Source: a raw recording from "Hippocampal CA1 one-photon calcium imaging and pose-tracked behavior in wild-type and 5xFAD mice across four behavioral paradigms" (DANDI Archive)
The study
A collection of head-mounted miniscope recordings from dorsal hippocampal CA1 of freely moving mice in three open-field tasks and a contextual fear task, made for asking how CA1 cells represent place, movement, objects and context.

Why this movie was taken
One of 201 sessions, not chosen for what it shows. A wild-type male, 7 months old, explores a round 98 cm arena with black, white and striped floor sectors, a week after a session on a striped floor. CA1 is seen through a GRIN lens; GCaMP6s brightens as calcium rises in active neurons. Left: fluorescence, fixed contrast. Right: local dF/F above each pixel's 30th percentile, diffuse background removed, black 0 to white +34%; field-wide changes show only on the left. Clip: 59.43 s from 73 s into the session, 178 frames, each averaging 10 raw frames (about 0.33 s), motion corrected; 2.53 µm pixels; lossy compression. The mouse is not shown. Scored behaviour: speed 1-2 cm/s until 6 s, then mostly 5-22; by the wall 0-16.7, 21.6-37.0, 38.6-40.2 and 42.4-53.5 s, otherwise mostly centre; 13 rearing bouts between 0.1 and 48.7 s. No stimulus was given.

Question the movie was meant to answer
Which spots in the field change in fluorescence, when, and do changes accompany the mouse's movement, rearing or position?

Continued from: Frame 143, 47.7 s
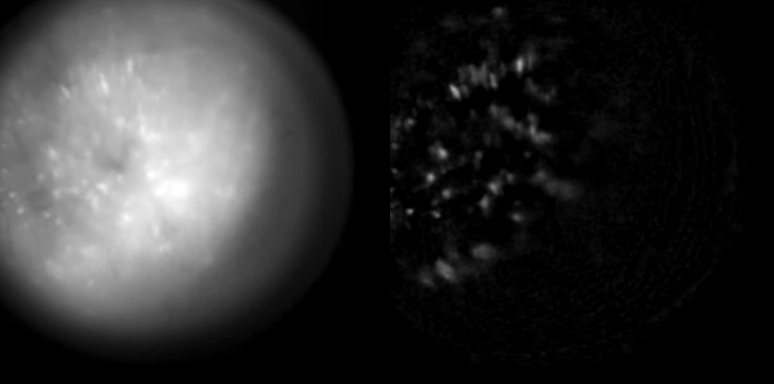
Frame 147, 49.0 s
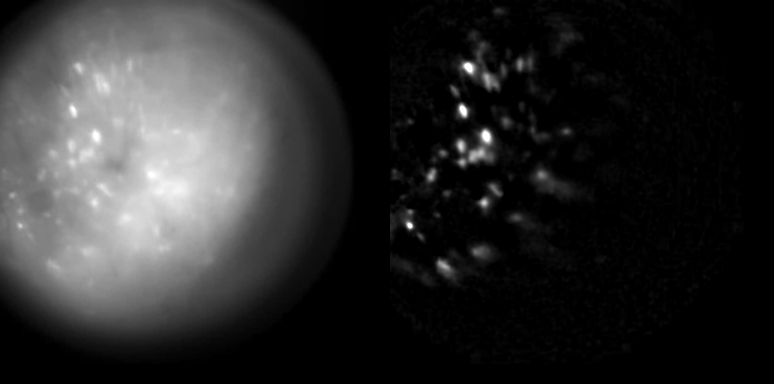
CA1 fires a near-synchronous burst across scattered cells while the mouse rears by the wall, a bout scored from 47.2 to 48.7 s. A packed group beside the dark patch, a soma outward of it, an upper-row soma and a small cell near the lens edge are faint or absent at 47.7 s, mostly detectable by 48.0 s and strong by 48.3 s, also in raw fluorescence. The active area more than doubles within a second. Because their onsets nearly coincide, shared excitatory drive is more likely than a series of separate place fields.

The cells then diverge: the packed group levels off around 48.5 s and begins losing calcium, whereas its inward neighbour, the outward soma and the upper-row soma brighten further by 49.0 s, probably through continued spiking.

The whole field rose just before the burst and drops about 5% between 48.3 and 49.0 s as the rear ends, equally in cell-free tissue and at the rim. That shared step is probably postural, optical or vascular rather than neuropil input driving the somata. Some tissue shift is possible, but steady climbs as the field dims are hard to explain that way. The burst starts about a second after the rear begins; rearing could contribute, but most earlier rears brought no comparable burst.

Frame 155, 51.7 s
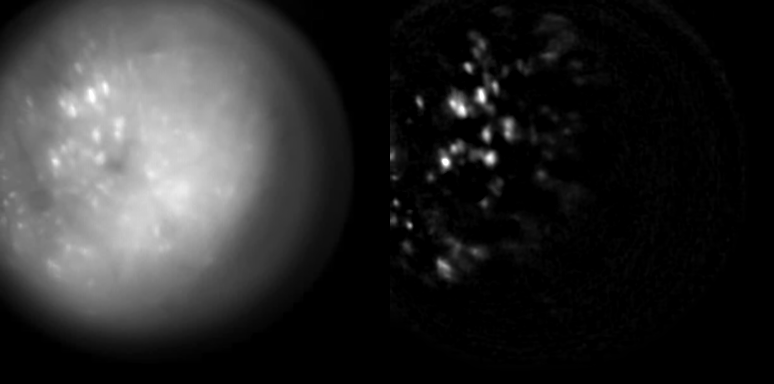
CA1's synchronous burst dies away over about two seconds, then a second scattered ensemble switches on. The three strongest cells of the burst, in the upper row, outward of the packed group and just inward of it, dim gradually from 49.4 s, as expected when calcium clears with little new spiking. Within the packed group, however, the inner-end soma climbs from 50.4 s and leads by 50.7 s, so this cell probably kept firing as its neighbours stopped.

Between 50.7 and 51.4 s, a soma at the lens-edge end of that group, an upper-row soma and a small outer cell become strong, the larger two clearly so in raw fluorescence. By 51.7 s, neighbours of the outward soma and a two-lobed pair near the dark patch have strengthened too. Shared drive or overlapping place fields could recruit them. The mouse remains by the wall and no rearing is scored after 48.7 s, so neither a wall crossing nor rearing explains this onset. A slight tissue shift may add to the weaker profiles.

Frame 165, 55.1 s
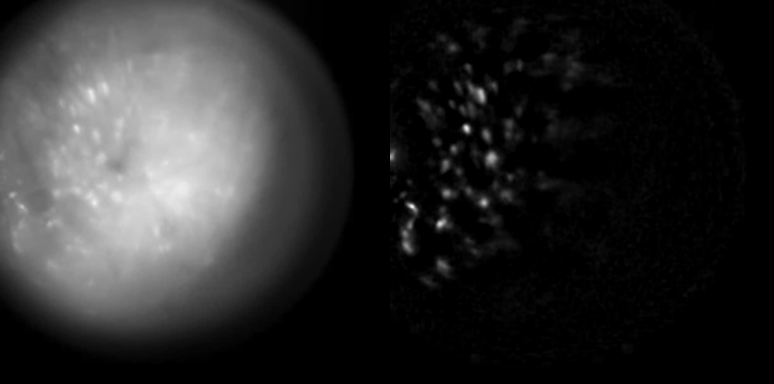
CA1's second ensemble loses calcium, and separate cells take over around the mouse's departure from the wall at 53.5 s. The packed outward group fades almost completely by 53.4 s, and the soma at the lens-edge end of its neighbouring group dims more slowly; the upper-row soma stays bright longer, suggesting continued spiking. A compact soma between these groups is weak at 52.7 s and intense by 53.4 s, so its burst began before the crossing. Below the dark patch, one soma jumps from weak to strong by 54.1 s, also in raw fluorescence, then dims, while a slimmer cell farther outward appears with it. These two suit off-wall place fields, with heading or speed as alternatives; no rearing is scored.

At the lens edge, a curved profile strengthens by 54.4 s and an elongated chain joins by 55.1 s. Adjoining somata stretched by the lens, or dendrites, could produce them. The whole field brightens about 3-5% as the wall is left, rim included, which could be tissue position, blood volume or light as well as activity. It is falling again by 55.1 s, so this shared change does not explain the chain, though a local focal shift may contribute.

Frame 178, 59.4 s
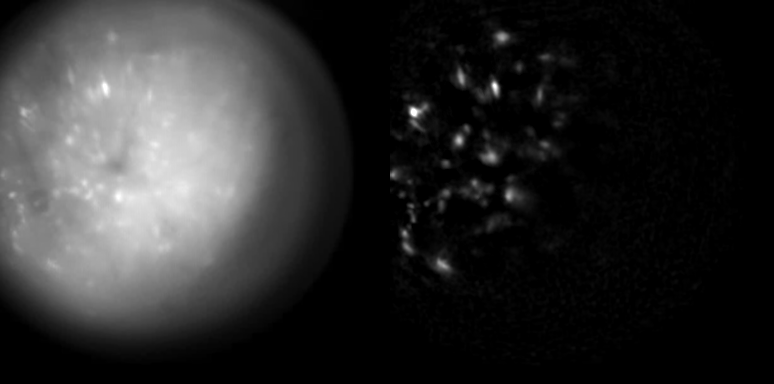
CA1 keeps replacing active cells while the mouse moves off the wall, so neither wall crossings nor rearing explains these onsets. An upper-row soma appears by 55.7 s, is intense by 56.4 s, also in raw fluorescence, then loses calcium slowly over three seconds, as after a strong burst with some continued spiking. Near the lens edge, a slender profile strengthens by 57.1 s, and a compact soma beside it overtakes it by 58.1-58.8 s. A soma at the inner end of the row below the dark patch is absent at 57.1 s, strong by 58.1 s and dimmer by 59.4 s. Such staggered bursts fit place fields in the centre, with heading or speed as alternatives.

The elongated edge chain breaks into separate spots as it fades, favouring adjoining somata over a dendrite. Across the minute, individual cells change on their own schedules amid occasional shared bursts; without the mouse's path and repeated visits, place tuning remains unproven.

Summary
CA1 pyramidal cells use a sparse code: few fire at once, and GCaMP6s reports each burst as a rise in somatic calcium that outlasts the spikes. Here the active set kept turning over for a minute; its resemblance to itself halved in about 3 s and was nearly gone after 10 s. While the mouse was nearly still and scored as rearing (0-6 s), a packed cluster brightened by 1.7 s and other cells followed in staggered order. Later, new cells took over singly or in small groups: beside the dark patch by 9.4 s, a lone soma by 11.8 s and a compact cluster near 19 s. More collective recruitment interrupted this turnover at 24.2-25.2, 32.6-33.2, 48.0-48.3 and 50.7-51.4 s. Sequential place fields could produce the staggered bursts, and shared excitatory drive the collective ones. The whole raw field also rose and fell by up to about 8%, equally in cell-free tissue and at the lens rim, so posture, blood volume or light is a likelier source than local neuropil.

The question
Partly answered. The movie shows clearly which spots change and when: compact somata on one side of the field, with largely different sets bright at 0.0, 12.1, 27.9, 43.6 and 59.4 s. Movement: cells switched on no more often around movement onset than while the mouse was still. Position: wall crossings do not time the changes consistently, and sets turned over during continuous wall contact (21.6-37.0 s). Rearing: whole-field brightness fell by 3-6% at the end of six of the 13 bouts (11.9, 15.0, 22.8, 34.8, 44.7, 48.7 s), more than chance timing allows. The same mouse's earlier session shows such falls, but two other mice do not, and the largest fall here (28.2-28.9 s) had no scored rear. Somatic brightening was only slightly concentrated in rears, about 45% of it in 38% of the time. Most cells' bursts match no scored behaviour. Place tuning cannot be tested without the path and repeated visits.

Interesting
1. One compact soma burst four times, near 18.5, 33.9, 37.6 and 41 s, each time beginning within a scored rear, once by the wall and three times off it. It did not fire in most other rears. It may combine rearing with place, heading or view; dorsal hippocampal activity during rears supports spatial memory in rats (PMC10105745). I am confident of the times, but the link is tentative, since the cell was picked from many. Test by aligning its trace with all rears, position and heading in the whole session.

2. Scattered cells switched on nearly together at 24.2-25.2 s, during fast running, and at 48.0-48.3 s, during a rear. Running makes a resting ripple unlikely for the first. Synchronous CA1 ensembles locked to theta occur in mice exploring new places, even while running (PMC12517686), though within about 25 ms, far below this frame rate. I am moderately sure of the synchrony, less of its cause, because tissue may shift. Test with simultaneous field recording and vessel landmarks to track focus.

3. Touching somata traded the lead, as in the bright cluster near 10 s and the packed edge group at 38.6-40.0 s. In freely moving mice, neighbouring place cells have no more similar fields than distant ones (PMC12933062). I am fairly sure they differ in timing, but not in tuning. Test with source extraction and place maps from the whole session.

